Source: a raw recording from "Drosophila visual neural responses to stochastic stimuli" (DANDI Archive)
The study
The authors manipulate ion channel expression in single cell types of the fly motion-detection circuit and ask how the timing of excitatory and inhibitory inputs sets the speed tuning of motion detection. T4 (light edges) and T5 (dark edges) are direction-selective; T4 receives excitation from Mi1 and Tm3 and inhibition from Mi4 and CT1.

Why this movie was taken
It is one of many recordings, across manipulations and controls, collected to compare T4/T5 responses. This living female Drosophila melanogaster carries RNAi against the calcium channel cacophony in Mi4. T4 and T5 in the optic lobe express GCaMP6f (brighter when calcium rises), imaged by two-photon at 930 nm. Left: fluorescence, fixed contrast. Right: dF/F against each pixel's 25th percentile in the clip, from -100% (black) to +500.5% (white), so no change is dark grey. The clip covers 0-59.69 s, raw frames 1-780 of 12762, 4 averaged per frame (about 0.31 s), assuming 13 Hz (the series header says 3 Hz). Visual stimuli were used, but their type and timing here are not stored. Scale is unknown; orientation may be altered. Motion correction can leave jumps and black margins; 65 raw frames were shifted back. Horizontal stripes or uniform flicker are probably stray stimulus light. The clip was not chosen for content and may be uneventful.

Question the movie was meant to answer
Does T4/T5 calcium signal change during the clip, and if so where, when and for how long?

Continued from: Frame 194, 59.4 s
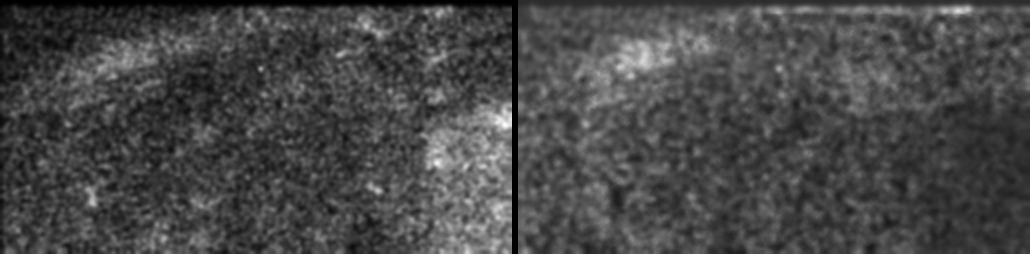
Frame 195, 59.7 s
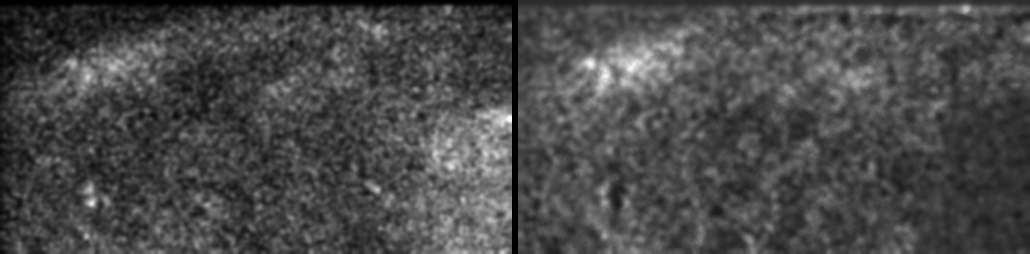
The T4/T5 neurites along the tissue margin strengthen their signal as the clip ends. The broad marginal band resolves into two or three brighter foci in dF/F, one elongated and pointing inward, and its strongest part moves along the margin; fluorescence brightens there too. The compact spot and the small spot beside the standing region stay close to their places, so sideways shift does not explain this. Calcium entry into a few neighbouring terminals or branches, perhaps as an edge reaches their columns, fits. A faint patch nearer the standing region also rises. It lies at the outer end of the inward path, where weak signal showed at 11.1 s before that sequence ran.

The stage reached therefore matches the first response at about 11 s, but no inward step is seen before the end. The added light is still rising. The clip thus supports brief local responses about every 12 s, tied to changes in display light, not a sustained population rise. No Mi4 effect can be assigned.

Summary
T4 and T5 neurons report the direction of moving light and dark edges. In T4, Mi1 and Tm3 excite while Mi4 and CT1 inhibit, and the relative timing sets direction and speed preference. Cacophony knockdown in Mi4 probably weakens its transmitter release.

The cells stayed near resting calcium until about 8.3 s. Small groups of neurites then responded five times: 8.3-13.5, 23.1-26.2, 32.9-36.3, 46.2-48.0 (with a weak remnant to about 51) and from 57.2 s to the end. The first two swept inward along one line, toward the compact spot; the third and fourth swept outward along a mostly deeper, parallel strip. The fifth repeated the opening of the first about 48.6 s later. Most sites faded in place within about a second, which suits calcium entry and clearance.

A separate diffuse rise grew from 8 to 13 s, held, and fell from 21 to 27 s; it grew again from 33 to 38 s, held, fell from about 47 to 51 s and returned from 57 s. It added the same light to labelled tissue, the bright standing region and empty space, so it is stray light, not calcium.

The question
Answered for this clip. The T4/T5 signal changes in small patches along the tissue margin and deeper inside, in bouts of about two to five seconds roughly every 12 s; most single sites last under a second or so. The best evidence is 23.7 s, 46.2-46.5 s and 47.4 s, with 12.3 s another strong site. Each bout falls while the stray light is rising or falling; the cells are quiet while it is steady. Two other knockdown flies share this timing, and a fly with the unmanipulated Mi1 driver responds at several of the same times, so the visual stimulus, not chance movement, probably drives the responses. The bright standing region shows no convincing response. Weak bands at 56.6 s are displacement. The clip alone cannot show speed tuning, separate T4 from T5, or reveal any Mi4 effect.

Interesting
1. Activity runs inward in two bouts and outward in the next two, on neighbouring parallel strips. T4 and T5 cells of each preferred direction end in one lobula plate layer (PMC7069908), so these may be two layers reporting opposite motion. Two other knockdown flies also show parallel strips. Fairly high confidence in the order, moderate in the layer reading. Test: align the responses with the stimulus log and label the layers anatomically.

2. Within each pair, the first bout comes as light rises and the second as it falls, over overlapping sites. Light edges driving T4 and dark edges driving T5 in the same layer would do this. Moderate confidence in the edge order; the cell assignment is a guess. Test: image T4-only and T5-only lines.

3. The recorded field jumps near 9, 13, 34 and 58 s, each time with rising light. Standing spots stay in place and largely keep their brightness, and most other flies show the same light without such jumps. The added light or active patches may mislead registration; real fly movement is less likely but not excluded. Test: inspect unregistered frames and film the fly.

